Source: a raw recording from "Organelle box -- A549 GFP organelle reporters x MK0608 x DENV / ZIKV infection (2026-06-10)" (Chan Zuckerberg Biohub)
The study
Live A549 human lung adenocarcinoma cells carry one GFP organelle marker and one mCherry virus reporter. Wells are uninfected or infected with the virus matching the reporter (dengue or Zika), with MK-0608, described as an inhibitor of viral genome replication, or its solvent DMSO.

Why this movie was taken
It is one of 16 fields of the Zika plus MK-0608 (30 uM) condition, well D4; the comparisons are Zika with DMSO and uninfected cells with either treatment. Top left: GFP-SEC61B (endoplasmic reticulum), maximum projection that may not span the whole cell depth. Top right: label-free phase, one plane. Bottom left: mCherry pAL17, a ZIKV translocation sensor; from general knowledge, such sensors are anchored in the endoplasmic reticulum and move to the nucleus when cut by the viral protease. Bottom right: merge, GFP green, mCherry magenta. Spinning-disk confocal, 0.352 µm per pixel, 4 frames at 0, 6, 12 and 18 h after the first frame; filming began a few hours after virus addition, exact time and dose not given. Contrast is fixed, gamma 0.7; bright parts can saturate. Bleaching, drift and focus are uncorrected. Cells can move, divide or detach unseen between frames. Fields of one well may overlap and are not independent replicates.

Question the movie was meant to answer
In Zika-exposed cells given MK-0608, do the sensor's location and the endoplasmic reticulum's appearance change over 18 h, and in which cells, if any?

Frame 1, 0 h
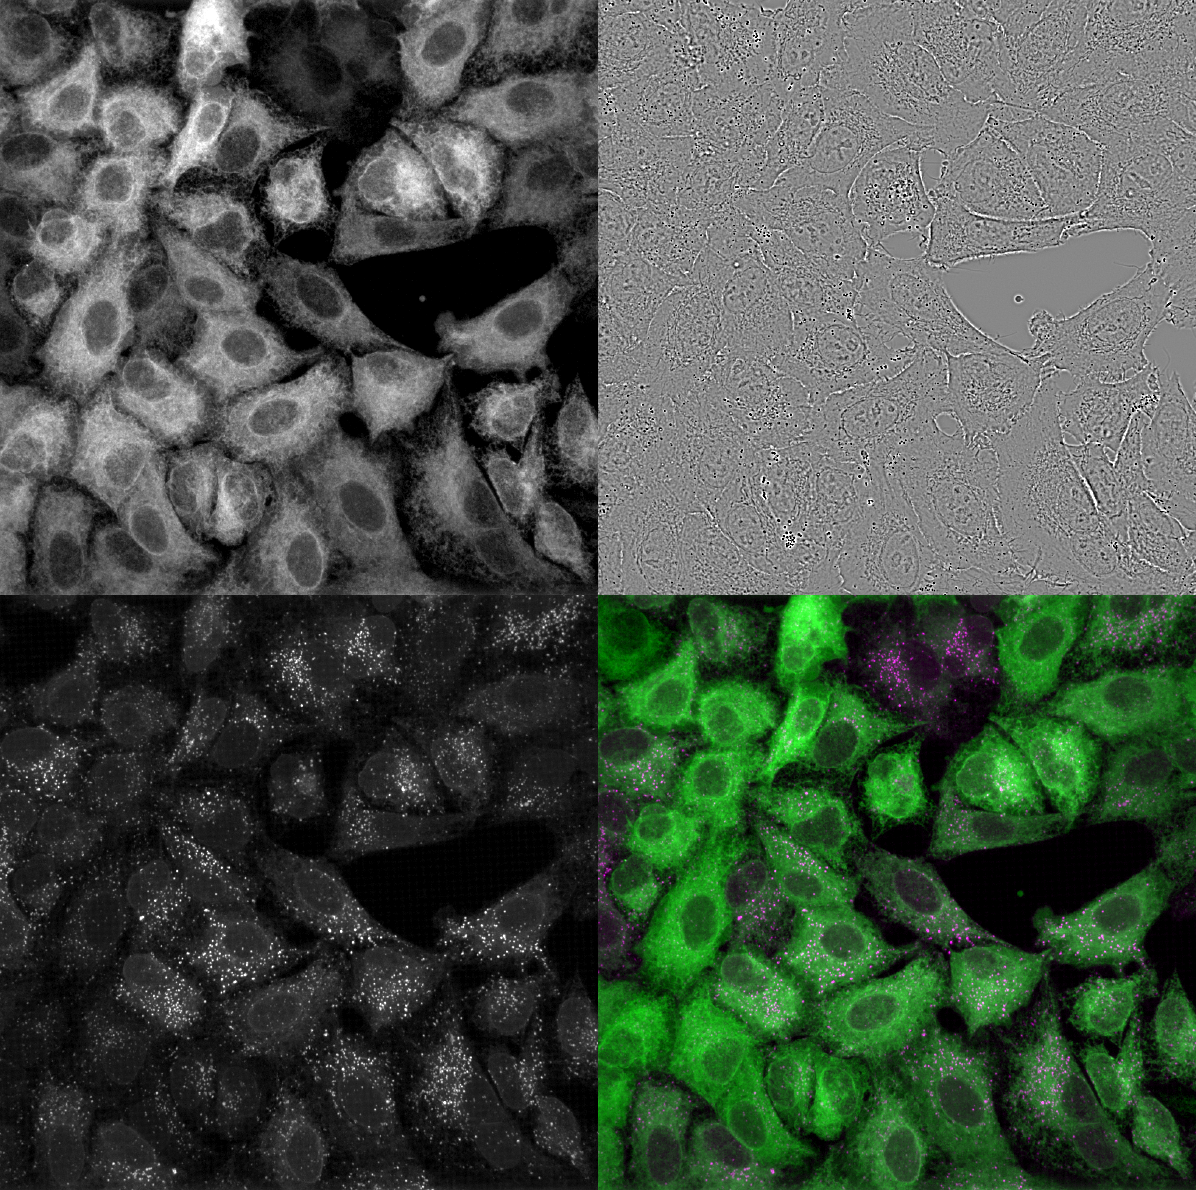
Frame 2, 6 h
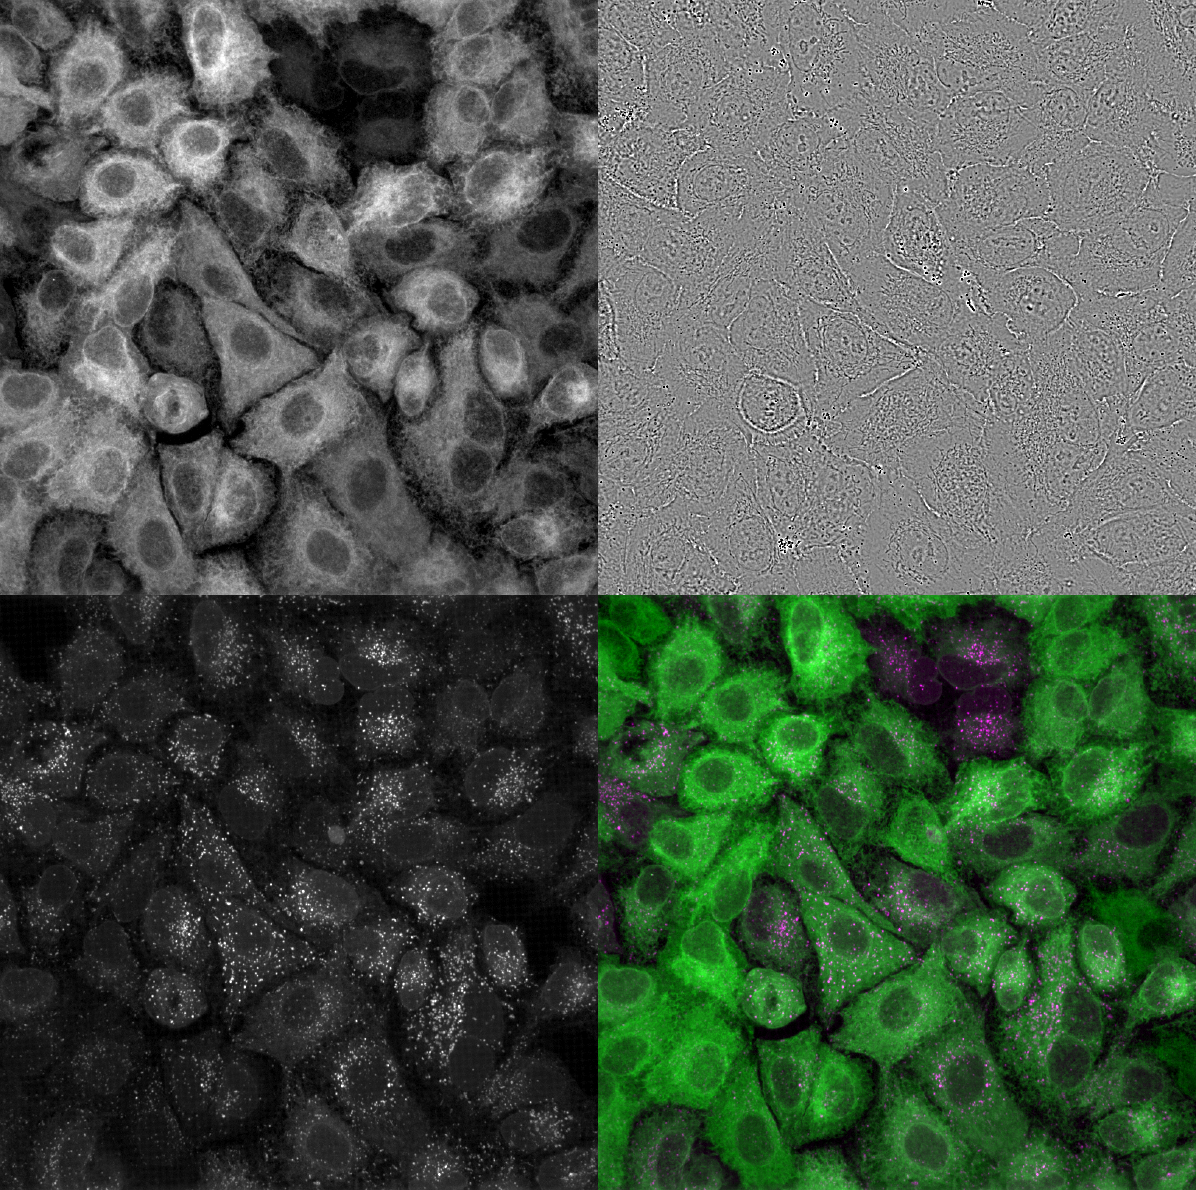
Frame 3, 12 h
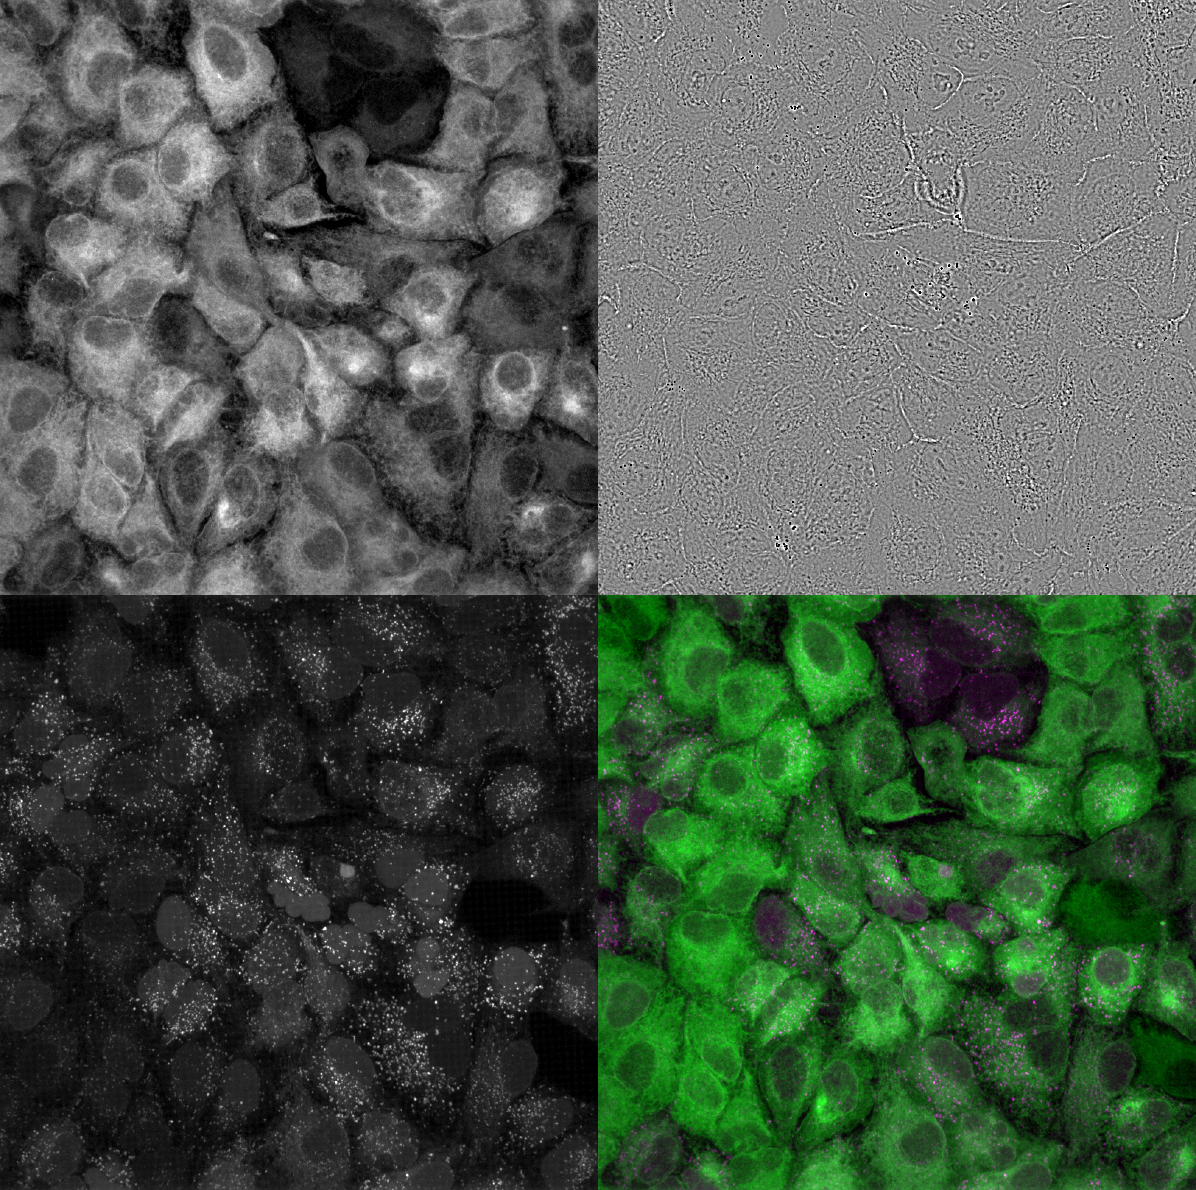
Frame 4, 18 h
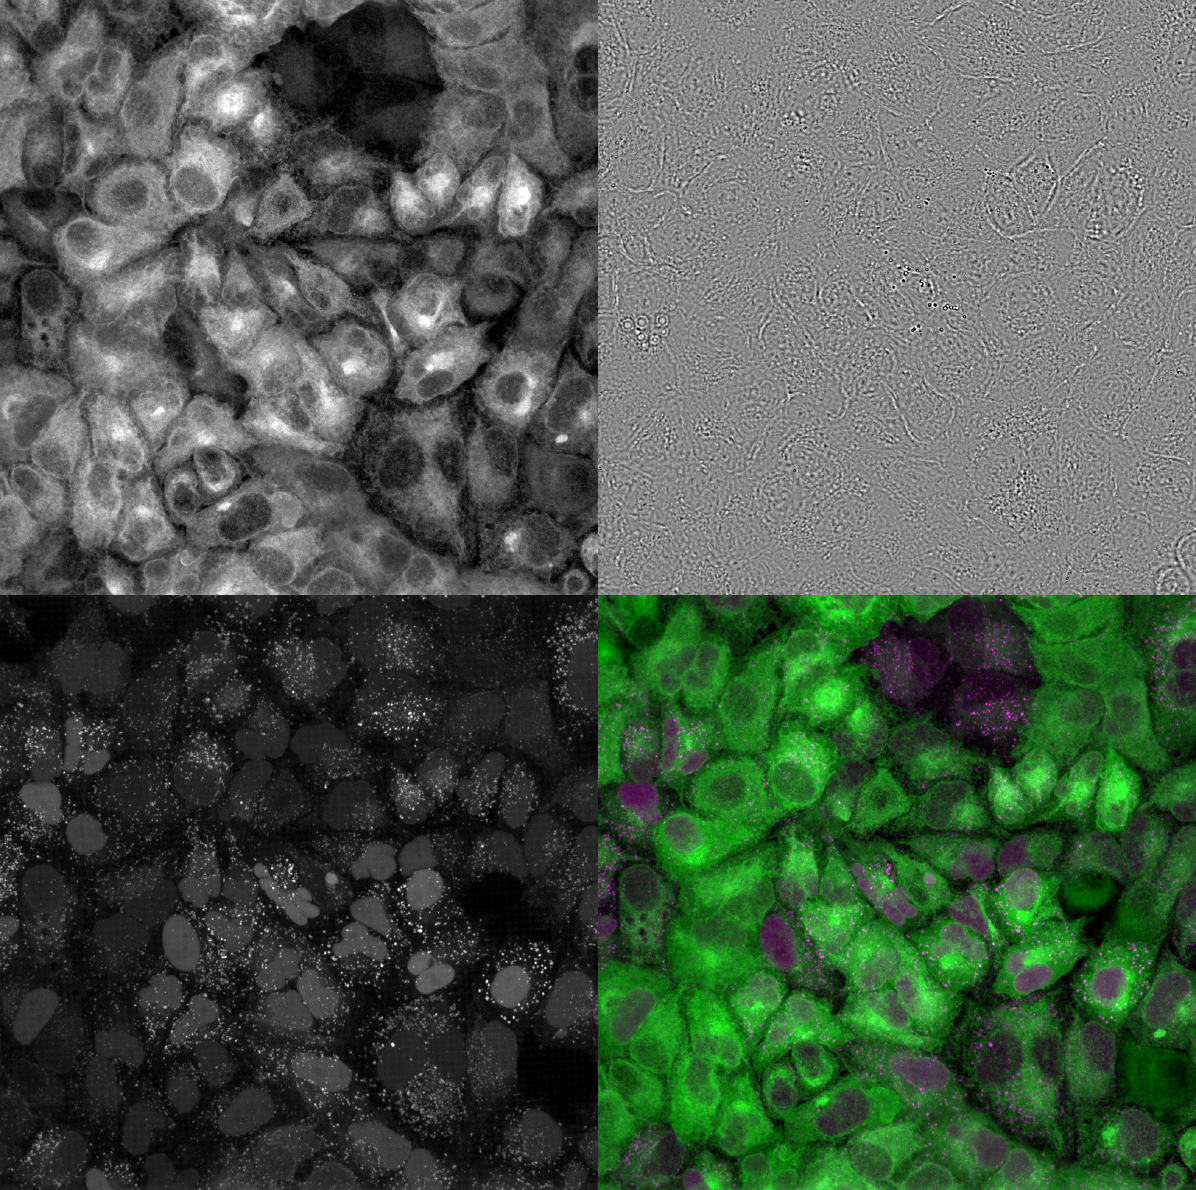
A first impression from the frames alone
Nuclear filling by the ZIKV sensor despite MK-0608. Seen: nuclear mCherry stays at the starting haze at 0 and 6 h, rises in some cells at 12 h, and is stronger in about 20 or more nuclei at 18 h. SEC61B stays low inside the clearest nuclei, so overlying ER is a poor explanation there. Inference: these cells make enough NS2B-NS3 to cut the sensor although the polymerase should be blocked. Breakthrough could come from poor conversion of the nucleoside to its triphosphate in some cells, late or low drug exposure, or translation of many incoming genomes. Per the notes, the uninfected comparison fields lack this rise and one DMSO field is about 6 h ahead.

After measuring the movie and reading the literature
Zika sensor reaches nuclei despite MK-0608, later
In three fields of one well of Zika-exposed lung cells given a drug meant to block viral genome copying, the sensor for the viral protein-cutting enzyme still moved into many nuclei, about 6 hours later than in one drug-free field, as the drug's published weak potency in these cells would lead one to expect.

First, what cannot be tested here: no viral RNA, dsRNA, NS3 or uncleavable sensor, one well per condition, one vehicle-treated Zika field (the second was refused), 6 h sampling, and unknown inoculum and drug timing. The cause below is inferred.

What is seen is clear. In Zika-exposed cells given 30 uM MK-0608, smooth mCherry-filled objects number 0, 0, 11 and 30 at 0, 6, 12 and 18 h. Of the last 30, 17 are also darker in SEC61B than their surroundings; overlying reticulum cannot explain those 17, and the other 13 are unresolved by this test. Ten of 11 objects at 12 h had a match at 18 h, and all 10 were brighter (chance matching 27%).

Two of two further fields of the same well repeat it (26 and 31 GFP-dark objects at 18 h). Neither uninfected field, with drug or vehicle, has any at the same threshold. The filling thus depends on virus exposure rather than drug, crowding or bleaching. GFP is a maximum projection that may not span the cell, which blurs the GFP test, but it is handled alike in the uninfected fields and cannot create this difference.

Drug fields at 18 h resemble the one vehicle field at 12 h in object number (30, 33, 39 against 31) and nuclear level (about 0.155 against 0.153): about one frame behind. Condensed SEC61B appears near filled nuclei in 3 of 3 drug fields. However, its area (1.3-1.5%) stays below the vehicle field at 12 h (3.9%) and even at 6 h (2.3%), at four detector settings, and at matched nuclear level its relative peak is lower (2.73 against 3.19, p=0.017; absolute peak p=0.33). The reticulum therefore lags more than the sensor, against a plain time shift.

The likely explanation is still ordinary. In A549 the compound's half-inhibitory dose against Zika is 42 uM by impedance, 60 uM by RNA and 15 uM by viability, with incomplete blocking delaying detection (PMC9431523). Thirty micromolar should slow the virus, not stop it. Vero cells are more sensitive.

Of the first reader's mechanisms, poor drug conversion is not needed, because the vehicle field is mosaic too. Translation of incoming genomes fits the weak reticulum response but not the late, rising signal. Late or low drug exposure, or a well difference, remains open. What is left as new is the single-cell view of a known delay and the possible extra reticulum lag, which needs more vehicle fields and replicate wells.

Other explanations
1. Protease from translation of incoming genomes with the polymerase effectively blocked (about 8%). For: the sensor reads protease, not RNA; ER condensation lags more than the sensor. ZIKV NS1-4B alone can cluster ER (PMC10754076), so condensates do not exclude it. Against: filling is late, still rising in 10 of 10 matches, and reaches the DMSO 12 h level; early, limited input translation should not do this (inference).
2. Drug absent, late or degraded in well D4, or the delay only a well/inoculum difference (about 14%). For: one well, timing and inoculum unstated. Against: all 3 drug fields are later than the DMSO field, but one DMSO field cannot exclude it.
3. Poor drug conversion in some cells as the main reason for the mosaic (about 4%). For: filling is mosaic. Against: the DMSO field is mosaic too, so uneven infection suffices. Untested.
4. Resistant virus (<1%): too early and widespread (inference).
5. Artefact: overlying ER, projection, focus, crowding, drug effect on sensor, dying cells (about 2%). Against: GFP-dark objects 17, 26, 31 with virus and drug, 0 and 0 uninfected at 18 h; rise in matched positions. An uncleavable sensor would settle it.

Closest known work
Nearest: PMC9431523 (opened, passages): ZIKV in A549 followed in real time with 7DMA; IC50 41.7 uM (72 h impedance), 60.4 (RT-qPCR), 14.6 (MTS); activity falls with time because incomplete blocking delays detection. Same: drug, cell type, virus species, delay. Differs: population impedance. Left as new: the delay seen cell by cell with a protease sensor and the ER, and weaker ER condensation than a plain 6 h shift predicts (one DMSO field).
PMC4862633 (opened, passages): 7DMA against ZIKV in Vero; EC50 1.3-20 uM; addition can wait to about 10 h; antigen nearly abolished at 11 uM. Differs: cell line, stronger block.
PMC6300258 (opened, passages): 7DMA 10-90 uM reduces but does not completely stop ZIKV in hepatocyte-like cells. Differs: cell type, RNA readout.
PMC5850402 (opened, passages): ZIKV protease cleavage sends NLS-GFP to the nucleus; uncleavable form built. Differs: no drug found in passages read.
PMC9640912 (opened, passages): ER-anchored reporter moves to the nucleus from about 8 h in DENV infection, with ER signal rise. Differs: DENV, no drug found.
PMC10754076 (opened, passages): ZIKV gathers ER into perinuclear compartments; NS proteins alone can. Differs: no MK-0608.
PMC12928577 (opened, passages): MK-0608 active against DENV2 in A549 at 24 h. Differs: DENV; IC50 table not seen.

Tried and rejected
Thresholding puncta-suppressed mCherry failed: perinuclear sensor gave many objects in every condition. GFP-dark nuclei were specific but incomplete and included gaps. The smooth-object detector marks bright perinuclear cytoplasm in uninfected fields (drug 3,1,3,2; vehicle 2,2,7,7); the GFP-dark rule brings both to 0 at level 0.10. The condensate detector has a 0 h background (0.4-0.7% of area, about half the 18 h value in drug fields), reduced at stricter settings (D4_4 0.05, 0.04, 0.19, 0.30%). Condensate proximity at 12 h was not significant in D4_5 or D4_13 (p=0.055, 0.23). With level >0.12 the drug fields at 12 h (4, 3, 9) exceed DMSO at 6 h (1), so the earlier part of the shift depends on threshold. Claim of a plain 6 h shift for everything was dropped: ER condensation lags more. Lobed or clustered filled nuclei are visible in infected fields, not measured. Second DMSO field refused.

